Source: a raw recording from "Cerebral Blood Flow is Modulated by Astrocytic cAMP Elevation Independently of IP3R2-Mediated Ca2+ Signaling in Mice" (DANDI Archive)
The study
The authors ask whether a rise in cAMP in mouse cortical astrocytes changes blood vessel diameter, and whether that needs calcium release through the IP3 receptor type 2 (IP3R2). Astrocytes express bPAC, a bacterial enzyme that makes cAMP under blue light, delivered by AAV. IP3R2 knockouts, startle and whisker stimulation serve as comparisons.

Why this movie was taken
It is one of many recordings of astrocyte cAMP around a blue-light pulse, in wild-type and knockout mice; it was not chosen for what it shows and may be uneventful. An awake male IP3R2 wild-type mouse, 18 weeks, is filmed over somatosensory cortex with a one-photon macroscope. Left: Pink Flamindo fluorescence in astrocytes (brighter with more cAMP); vessels are dark, single cells unresolved. Right: smoothed brightness change from the first 18 s, from -12% (black) through no change (mid-grey) to +12% (white). Blue light is on from 18.9 to 19.9 s; the even flash then is light leaking into the camera. The excerpt runs 0 to 119.2 s in 150 frames, each averaging four raw frames (about 0.8 s per frame). Blood volume, movement and bleaching also alter brightness; motion and bleaching are uncorrected. Scale not recorded; the view may be rotated or mirrored.

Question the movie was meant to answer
Does astrocyte indicator brightness change after the blue-light pulse and, if so, when, where and in which direction?

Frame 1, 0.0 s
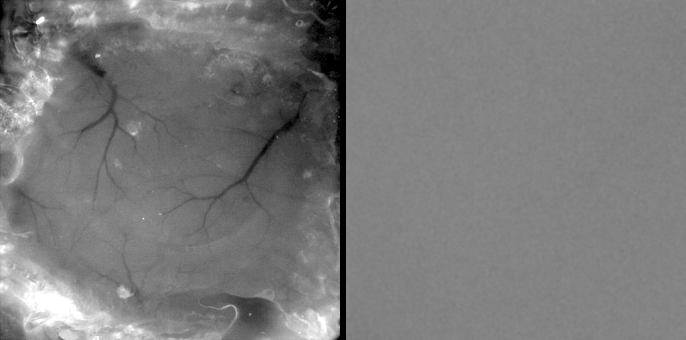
Astrocytes tile this patch of somatosensory cortex, and in general their fine processes contact synapses while their endfeet wrap the blood vessels, so they are placed to link neural state to blood flow. Their cAMP normally rises when noradrenaline or other transmitters activate Gs-coupled receptors and adenylyl cyclase, and falls as phosphodiesterases break it down. bPAC bypasses the receptors: blue light should make the astrocytes produce cAMP directly. Pink Flamindo then reports whether cAMP rises, and the wider study asks whether that changes vessel diameter and needs calcium release through IP3R2, which this mouse still has.

At this moment the astrocytes are at rest with respect to the stimulus, about 19 s before the light. Indicator fluorescence forms a diffuse haze over the cortex, pooled from many unresolved cells. Branching surface vessels stand out dark, since they lack indicator and their haemoglobin absorbs light. The very bright rim is probably tissue or material at the window edge rather than astrocytes with high cAMP.

The change map is nearly uniform mid-grey, so brightness sits close to its own baseline mean, with no local cAMP event evident. That says nothing about absolute cAMP. Because haemoglobin absorbs light, later blood-volume changes could also alter this signal.

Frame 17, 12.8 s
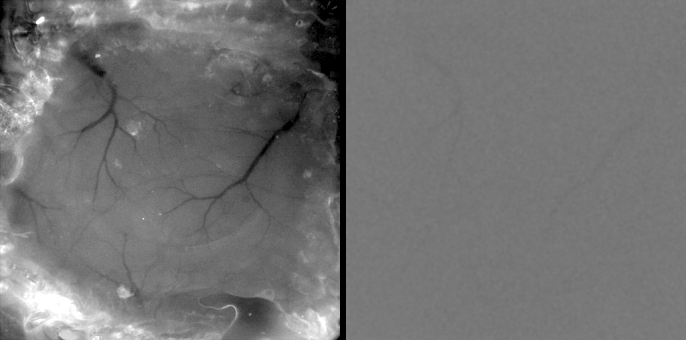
The cortex shows no clear biological event here, about 6 s before the blue light; the astrocytes and vessels are probably at rest while the recorded light level shifts slightly. Through 12.0 s the signal stays within about 0.5% of its mean. At 12.8 s it falls to about 0.8% below baseline, and the two large vessel trees appear in the change map as faintly darker lines.

The dimming is almost the same over cortex, vessels, bright window rim and the dark corner outside the window. Fuller vessels and capillaries would absorb more light in the tissue, and a fall in astrocyte cAMP would lower Pink Flamindo fluorescence there, but neither should dim the rim and corner equally. A small change in illumination or detection is therefore the simplest reading.

The vessel trace, roughly 0.3-0.4% darker than adjacent tissue, is only slightly larger than the vessel fluctuation already seen since the start. A brief rise in blood volume, as in vasomotion or arousal in an awake mouse, could add to it but is not needed. bPAC cannot be involved, since it has not yet been lit.

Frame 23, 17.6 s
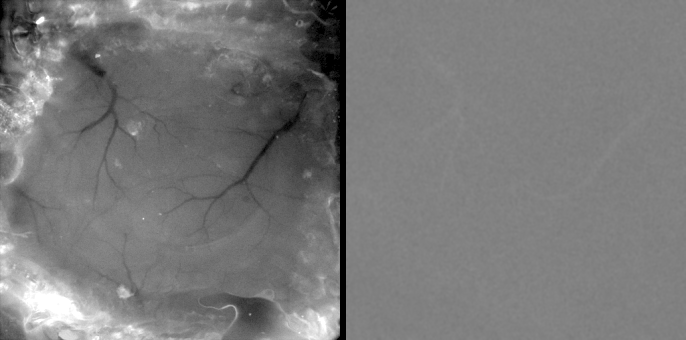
The cortex shows no sustained change before the light, so this interval serves mainly to show how much the baseline fluctuates. The darker vessel trace is gone by 13.6 s, and the tissue stays close to its mean through 16.8 s. At 17.6 s both large vessel trees turn faintly lighter than baseline while the whole field brightens slightly, still before the blue pulse.

Less blood in those vessels would let more light through and could produce this pattern. However, traces that appear or vanish within about 0.8 s fit slow vasomotion poorly. Small focus shifts as the awake mouse moves could change vessel contrast, and a little extra background light would raise dark vessels proportionally more.

A cAMP change in the astrocytes is an unlikely cause, because the trace follows the vessels and reverses sign. bPAC has not yet been activated, so a response to the pulse should outlast these single-frame fluctuations of about 1%.

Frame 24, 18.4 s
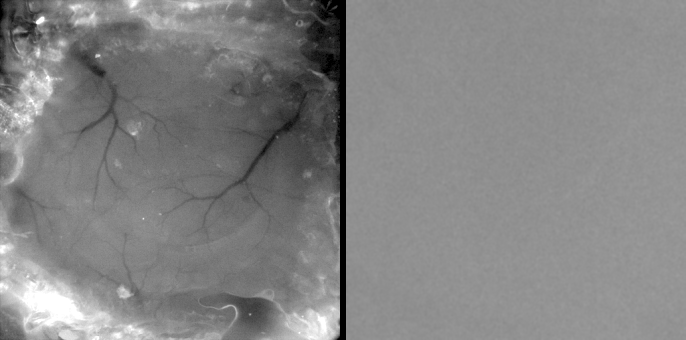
The astrocytes show no identifiable cAMP response yet. The whole field, including the vessels, the bright window rim and the dark area outside the window, rises by about 1.3-1.9% above baseline, up from near zero in the previous frame. Astrocyte cAMP should not raise the signal equally over vessels and rim, and blood leaving the tissue should mark the vessel trees, whose pale trace has instead faded.

Added light is therefore the likely cause. The absolute increase is almost the same over the darkest and brightest parts of the picture, as expected from an even leak rather than from a change in an indicator confined to astrocytes. This frame averages four raw frames, so it probably includes the first sliver of the blue pulse.

Any bPAC-driven rise must be judged after the light goes off, by whether it persists in the cortex but not at the rim.

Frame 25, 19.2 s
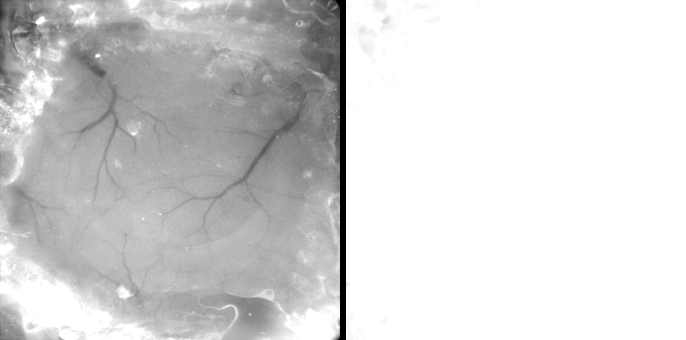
The astrocytes are now under the blue light, so bPAC should be absorbing it and starting to convert ATP to cAMP, but this frame cannot show whether it does. Tissue, vessels and window rim all brighten at once, the cortex by about 17%, and almost the whole change map passes its +12% limit. This is the expected light leak, and it hides any Pink Flamindo change. The main vessel trees keep their course with no obvious change in width, although added light lowers their contrast and could hide a small one.

In other work, the cAMP signal from a 50 ms flash on bPAC in neurons fell by half only after about 10 s (PMC8522238), so cAMP could keep rising in the dark. Pink Flamindo is built from mApple (PMC5544736). Another mApple-based sensor stayed brighter after blue light, with a decay constant near half a second (PMC11095934), so an afterglow of a second or so would not prove a cAMP rise.

The even rise at 18.4 s has nearly the same distribution as this flash at about a tenth of its size, which supports an early sliver of the pulse as its cause.

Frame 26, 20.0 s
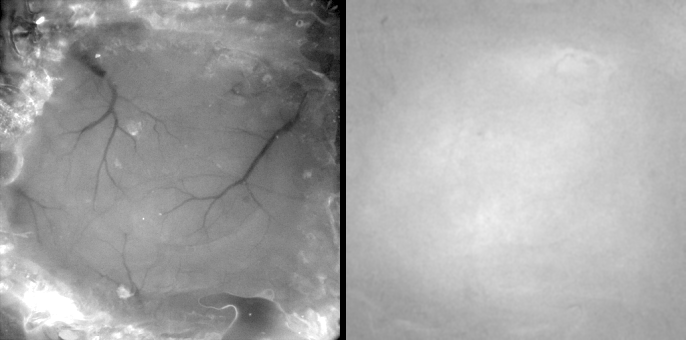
The astrocytes may now be entering a cAMP rise, but this frame alone cannot establish it. The flash has largely gone, yet cortical fluorescence remains roughly 6-9% above baseline over the middle of the window, falling to about 3-5% toward the edges. That exceeds the earlier 1-2% fluctuations. The large vessel trees leave almost no trace in the change map, so the signal has risen there by a similar proportion to the tissue. This fits a change in the surrounding fluorescence, which spreads over the vessels as blur, better than simple added light or a vessel-specific change in blood.

bPAC making cAMP most strongly where blue light and expression are highest could produce this pattern. However, the rim and a curled structure near the window edge also brighten, so part of the rise is probably non-astrocytic: a last sliver of the pulse within the averaged frame, or light-induced alteration of fluorescence. These should fade quickly, whereas accumulating cAMP should persist or grow. The vessels show no clear width change.

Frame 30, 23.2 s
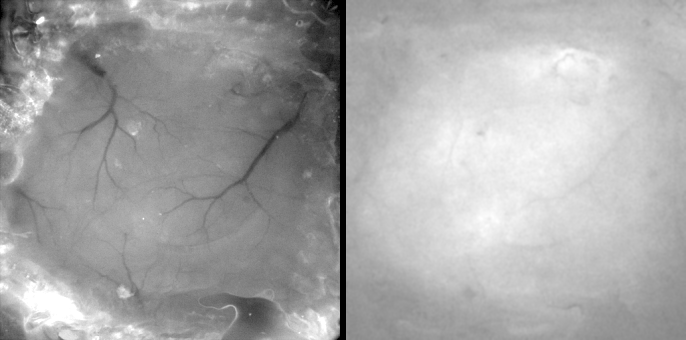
The astrocytes are probably accumulating cAMP in the dark. More than 3 s after the light went off, Pink Flamindo fluorescence over the middle of the cortex has not decayed. After a dip to about 8% at 20.8 s, when the last leaked light is gone, it climbs to roughly 9-10% above baseline, while the outer window is near 2-5%. bPAC that stays active after the pulse, making cAMP faster than phosphodiesterases remove it, would give this broad rise, largest where light and expression are strongest.

Part of the final step is less specific: at 23.2 s the outer margin also brightens by 1-2% within 0.8 s, which suggests a small movement of the awake mouse. A direct light effect on the indicator is a weaker alternative than at 20.0 s, because in other work blue light alone raised Pink Flamindo little (PMC5544736) and a related sensor's light artefact decayed within about 1 s (PMC11095934). This recording has no bPAC-free control, however. The curled structure near the window edge also stays bright, so it does not fade quickly as I suggested it might.

The right-hand vessel trunk is briefly paler at 20.8 s, then slightly darker than surrounding tissue by 23.2 s, as is a branch of the other tree. That could mean early dilation, but brighter tissue around indicator-free vessels or movement could do the same, and no width change is clear.

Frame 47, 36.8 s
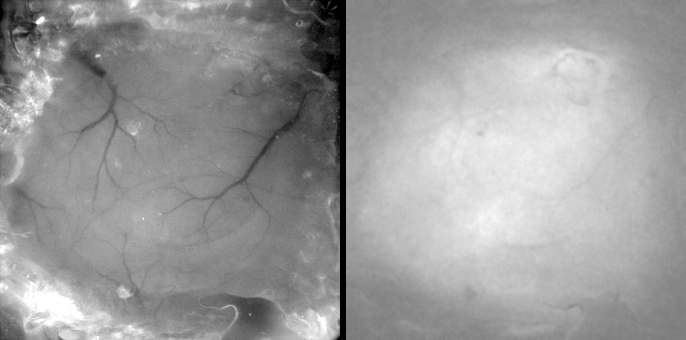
The astrocytes probably hold an elevated cAMP level through this interval, close to a plateau. Pink Flamindo fluorescence over the middle of the cortex stays roughly 9-10% above baseline through 32.0 s, then eases to about 8-9% by 36.8 s, 17 s after the light. Synthesis by still-active bPAC may be roughly balanced by phosphodiesterase breakdown, although slow clearance or indicator unbinding could also hold the signal up.

The outer window fades to about 1-3%, so the response becomes more confined to the centre. Weakly stimulated astrocytes may be clearing their cAMP sooner, or bleaching may be lowering the whole field. The curled structure stays bright along with the tissue around it.

Both vessel trees turn pale at 24.0-24.8 s while the outer margin is brighter than usual, which fits movement. From about 28 s the right trunk instead stays roughly 0.4% darker than adjacent tissue in most frames, with weaker moments, and the left branches join it intermittently. Indicator-free vessels inside brighter tissue would gain contrast in this way without dilating. Most vessel widths change by less than about 3%, so a large dilation is not present, though a small one cannot be excluded.

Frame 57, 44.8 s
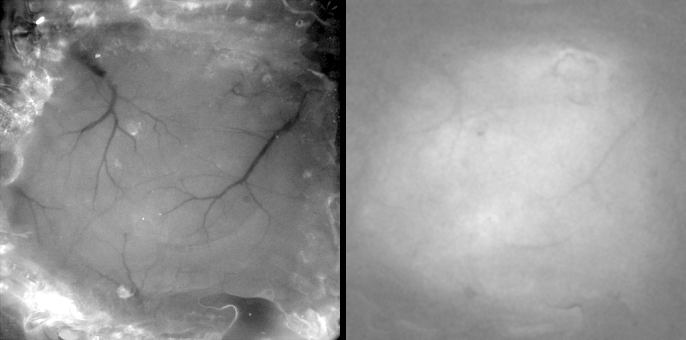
The astrocytes probably pass from the cAMP plateau into a slow decline. Pink Flamindo fluorescence over the central cortex eases from about 8-9% to about 7-8% above baseline, still well beyond the earlier 1-2% fluctuations 25 s after the light. The decline is gradual and the spatial pattern keeps its shape, as expected if bPAC is returning to its dark state and phosphodiesterases are beginning to outpace synthesis. Bleaching could contribute to the same slow loss, so this slope is not a clean measure of cAMP clearance.

Two compact bright bodies, one beside a branch of the left vessel tree, remain darker than their surroundings in the change map. They are probably autofluorescent material that shares less of the rise, which argues against a uniform gain in illumination.

The right trunk remains darker than adjacent tissue through nearly all of this interval, weakest near 41.6 s and strongest at 40.0 and 44.8 s, when it reaches about 0.7%. The left tree follows more weakly. Vessel contrast has therefore deepened for many seconds rather than flickered, as the brighter tissue around indicator-free vessels would produce. Most measured widths change by no more than about 2%, so dilation is not shown, although a change that small cannot be ruled out.

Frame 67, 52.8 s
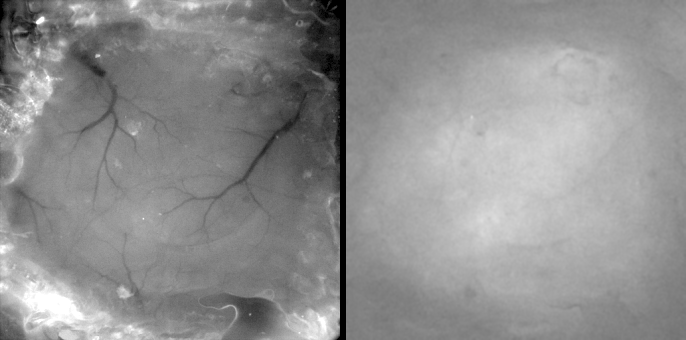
The astrocytes are probably clearing cAMP faster than bPAC now makes it, as the slow decline continues. Over the central cortex, Pink Flamindo fluorescence falls from about 7-8% to about 6% above baseline, 33 s after the light, while the outer window stays near 0-2%. A loss concentrated where the response was largest fits phosphodiesterase breakdown better than uniform bleaching, which would lower the edges by a similar percentage. Bleaching focused where illumination is strongest could still contribute.

The decline is interrupted at 48.8-49.6 s, when the centre recovers by about 0.7%, one outer corner brightens by about 3% and the left vessel tree turns faintly pale. All three largely reverse by 51.2 s. Because the change is greatest at the corner and marks the vessels, a small movement of the awake mouse fits better than renewed cAMP synthesis.

The curled structure near the window edge dims along with the tissue around it, so whatever raised its signal is at least partly reversible, or it is partly lit by neighbouring fluorescence.

The right trunk's dark trace weakens as the tissue fades, nearly vanishing at 46.4 s and during the disturbance, and is modest at 52.8 s. Contrast falling with tissue brightness favours an indicator effect over dilation, and no vessel is visibly wider.

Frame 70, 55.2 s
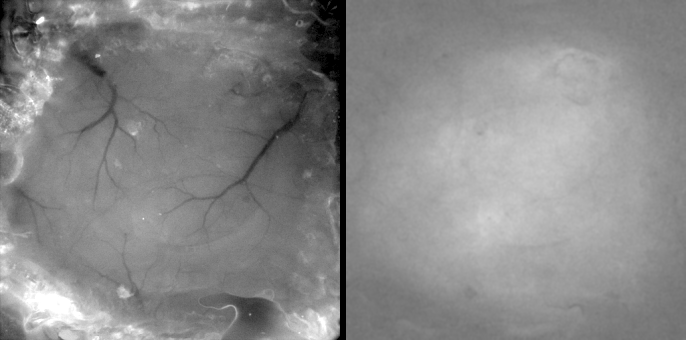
The astrocytes probably still hold raised cAMP 35 s after the light, with no separate new event over these 2.4 s. Pink Flamindo fluorescence over the central cortex slips from about 6% to roughly 5% above baseline, and the brightest central patches stay in place, as expected if the same stimulated astrocytes are slowly clearing what they made.

Most of this small loss comes in the last 0.8 s and includes the outer window, which falls close to baseline at the right side. A drop this quick and widespread is no larger than the pre-light fluctuations, so a brief change in blood volume, focus or illumination could explain it as well as phosphodiesterase activity. Because the edges now dip too, my 52.8 s argument from centre-weighted loss should rest on the longer trend.

The faint traces along both vessel trees largely fade by 53.6 s, and vessel widths look unchanged, so there is still no sign of a lasting diameter response.

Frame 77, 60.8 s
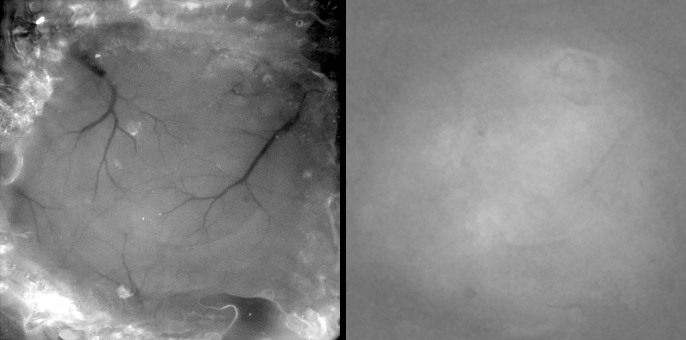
The stimulated astrocytes are probably still clearing cAMP: 41 s after the light, Pink Flamindo fluorescence over the central cortex has eased from about 5% to roughly 4-4.5% above baseline, a little under half its peak rise. The signal steadies or recovers slightly at 56.0 s before falling again, so part of the quick drop at 55.2 s was fluctuation. The brightest central patches soften in place rather than spreading, as expected if each region loses its own cAMP to phosphodiesterases while bPAC activity fades.

The outer window is now near its pre-light brightness. Because uncorrected bleaching could pull the whole field down, that need not mean cAMP there is fully back to rest, and the central decay may look faster than it is.

The right trunk keeps a weak dark trace, about 0.2-0.5% below adjacent tissue in most frames from 56.8 s, and the left tree shows one at 59.2 s. This is on average weaker than near the plateau, as expected if the vessels stand out mainly because the tissue around them is brighter. Vessel widths look unchanged, so dilation remains unsupported.

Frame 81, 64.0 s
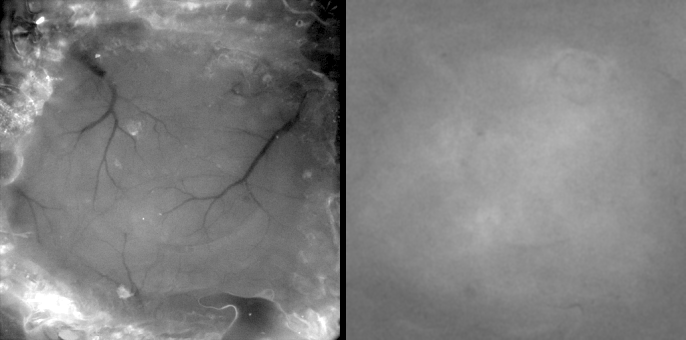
The stimulated astrocytes have probably lost a little more cAMP by 44 s after the light, but a brief disturbance makes the loss over these 3 s hard to measure. Pink Flamindo fluorescence over the central cortex slips from about 4-4.5% to roughly 3-3.5% above baseline, and the same central patches remain brightest, as expected if phosphodiesterases are slowly clearing the same response.

The decline is not smooth. At 62.4 s the centre rises by nearly 1% and the outer window brightens by 1-2%, most toward one corner, while small streaks appear at the window margin. The right trunk's dark trace is lost and the left tree turns faintly pale. The corner and margin have mostly reverted by 64.0 s, when the left tree is still pale. Marks at fixed, non-astrocytic edges, with a slight sideways shift of the image, suggest a small movement or focus shift of the awake mouse rather than renewed cAMP synthesis.

The trunk trace is still present at 61.6 s and goes only with this disturbance, so its loss says little about vessel diameter. Vessel widths look unchanged.

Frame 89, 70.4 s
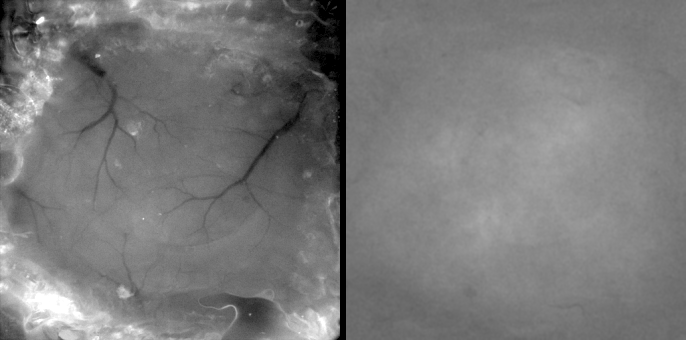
The stimulated astrocytes probably keep a small remnant of their cAMP rise 50 s after the light ended. Pink Flamindo fluorescence over the central cortex slips from about 3-3.5% to roughly 2-2.5% above baseline, and the same central patches remain brightest. This fits slow phosphodiesterase clearance with little new synthesis by bPAC. The rise is now close in size to the pre-light fluctuations, so its fixed location and long decline are better evidence for it than its amplitude.

The outer window also dims, parts of it slightly below baseline. Bleaching, more blood absorbing light, or cAMP below its earlier resting level could do that; bleaching is the simplest explanation, and would make the central decay look too fast. One outer corner brightens at 67.2-68.0 s and then reverts, too briefly and peripherally to suggest renewed cAMP synthesis.

The right trunk's faint dark trace returns at 66.4-67.2 s and fades again, with no visible change in width.

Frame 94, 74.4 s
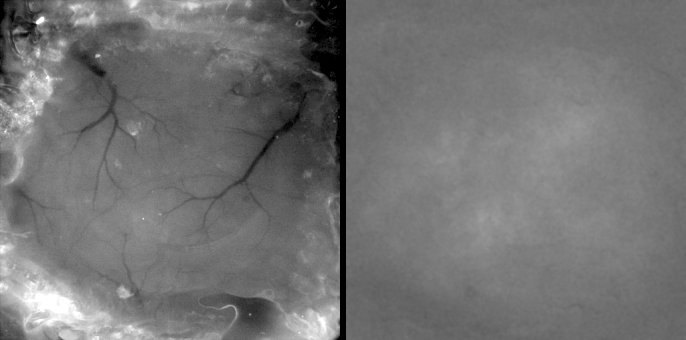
The stimulated astrocytes probably still hold a little extra cAMP 54 s after the light, with no separate new event over these 4 s. Pink Flamindo fluorescence over the central cortex slips from about 2% to just under 1% above baseline, while the outer window sits about 1-2% below it. The same central patches remain the brightest, as expected if the cells stimulated most are the last to finish clearing by phosphodiesterases.

The difference between centre and edge, about 2%, is a better guide than brightness alone, because a uniform bleaching loss would largely cancel out of it. It is a little over a third of its size near the peak, so the central decay is unlikely to be uniform bleaching alone, though stronger bleaching at the centre could contribute.

At 72.0 s one outer corner brightens as the right trunk's trace faintly appears, and both revert by 72.8 s, which suggests movement rather than dilation. Vessel widths look unchanged.

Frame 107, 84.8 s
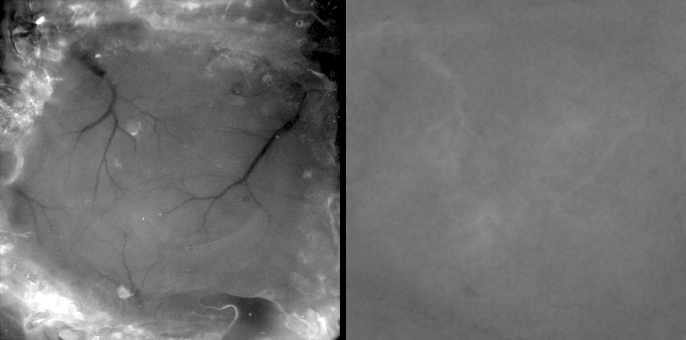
The stimulated astrocytes have probably cleared most of their extra cAMP by about 65 s after the light. Pink Flamindo fluorescence over the central cortex slips from just under 1% above baseline, crosses it at about 78-80 s and sits about 0.4% below it at 84.8 s, while the outer window is about 1.5-2% below. The same central patches remain faintly brightest, but the centre-to-edge difference shrinks to about 1%. A narrowing difference fits phosphodiesterase clearance of a local rise better than uniform bleaching, and the patches that remain suggest a small remnant of cAMP.

Both large vessel trees turn slightly paler than the surrounding tissue by 83.2 s and stay so at 84.8 s, by about 0.5-0.8%, the reverse of the earlier dark traces. Less blood in these vessels, as in mild constriction, could do this. However, one outer corner brightens and the image shifts slightly sideways with them at 83.2 s, both then largely reverting. A weaker pale trace appeared before the light at 17.6 s, and vessel widths look unchanged. Movement or focus shift therefore remains at least as likely.

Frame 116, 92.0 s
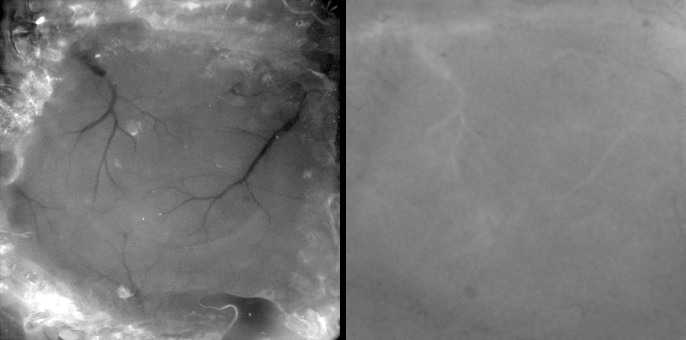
The stimulated astrocytes probably keep only a small remnant of their cAMP rise, and the abrupt brightening at 92.0 s is unlikely to be renewed synthesis. Through 89.6 s the same central patches stay faintly brightest, with the centre about 1% brighter than the edges, as expected near the end of phosphodiesterase clearance. One outer corner then brightens by 91.2 s. Within another 0.8 s that corner and the adjoining window margin rise by a further 2-3%, the central cortex by only about 1%, and both vessel trees turn pale.

A second bPAC response should again be strongest centrally. Here the corner leads and the margin changes most, with a dark line at a fixed edge there and a bright streak along the window margin, so movement or focus shift fits better. Less blood in the vessels could contribute, but vessel widths look unchanged.

The pale trace seen at 84.8 s is gone by 86.4 s, and the right trunk is faintly dark at 87.2 s, which weakens the mild constriction I considered.

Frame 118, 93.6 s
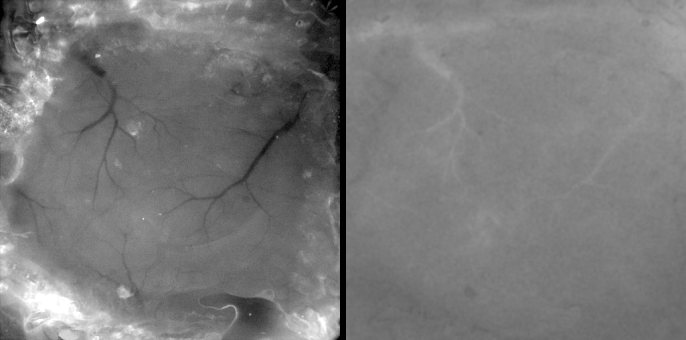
The surface vessels stay pale here while the astrocytes show no renewed cAMP rise. Both large vessel trees remain about 0.6-1.2% brighter than adjacent tissue at 92.8 and 93.6 s, and the trace reaches finer branches. Meanwhile the central cortex dips slightly at 92.8 s, then sits within about 0.3% of baseline, with the central patches still only faintly brighter than their surroundings.

Because the vessel signal persists as the tissue dims, added background light alone does not explain it. Mild constriction, for example during brief arousal, would leave less light-absorbing blood in the vessels and could do so. However, the streak at the window margin and the adjoining corner stay about 2% bright over the same frames, and the image shifts slightly sideways at 92.8 s, so the brain may have settled at a slightly different position or focus. That would lower vessel contrast and alter the margin together, and is at least as likely. Vessel widths look unchanged, and at 74 s after the light, a link to bPAC cannot be inferred.

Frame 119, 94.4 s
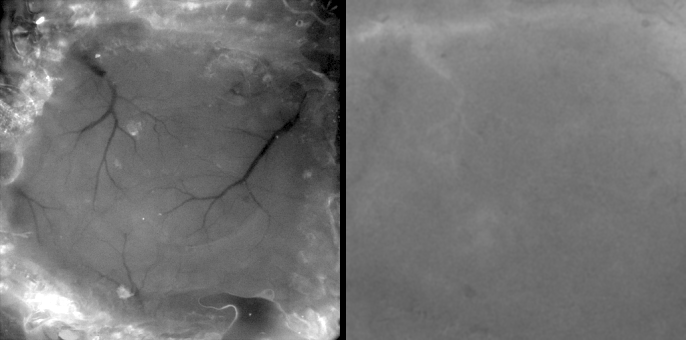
The right surface vessel tree loses its pale trace within 0.8 s, while the left tree stays pale, mainly along its upper trunk and more weakly along its branches. The central cortex dims by about 1.3%, to about 1% below baseline. Blood returning to the vessels and capillaries would absorb more light and could do both on the right, but a change this fast, and so different between the two trees, fits a small movement or focus shift of the awake mouse at least as well. Vessel widths look unchanged.

The bright streak at the window margin persists beside the left tree as the right trace disappears. The field is therefore not changing evenly, as expected if part of the window has tilted or shifted in focus more than the rest.

The astrocytes show no new cAMP response. The brightest central patch remains only about 0.3% brighter than the tissue around it, a possible remnant of the earlier rise, while bleaching may contribute to the below-baseline level.

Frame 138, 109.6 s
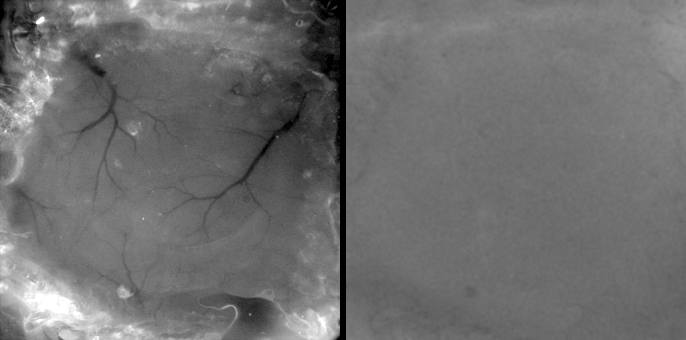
The stimulated astrocytes have probably returned close to their resting cAMP by 90 s after the light. The central patches stay barely brighter than nearby tissue through 102.4 s, then almost merge with it by 109.6 s, while the central cortex sits about 1-1.5% below baseline. Phosphodiesterases have probably removed nearly all the extra cAMP, though the end of clearance cannot be timed precisely. Bleaching is the simplest reason for the level below baseline.

The vessel trees turn pale repeatedly. Both are most clearly pale at 95.2-96.0 s, by about 0.6-1.2% relative to adjacent tissue, so the right tree's loss at 94.4 s was only a brief interruption. They fade by 97.6 s, return at 99.2 s and again at 101.6-103.2 s, when the left tree is stronger, and are nearly gone by 109.6 s. The bright streak at the window margin generally strengthens and fades with the left tree, which favours movement or focus shift, although changing blood content remains possible. Vessel widths show no consistent change across both trees, so no lasting vascular response is shown.

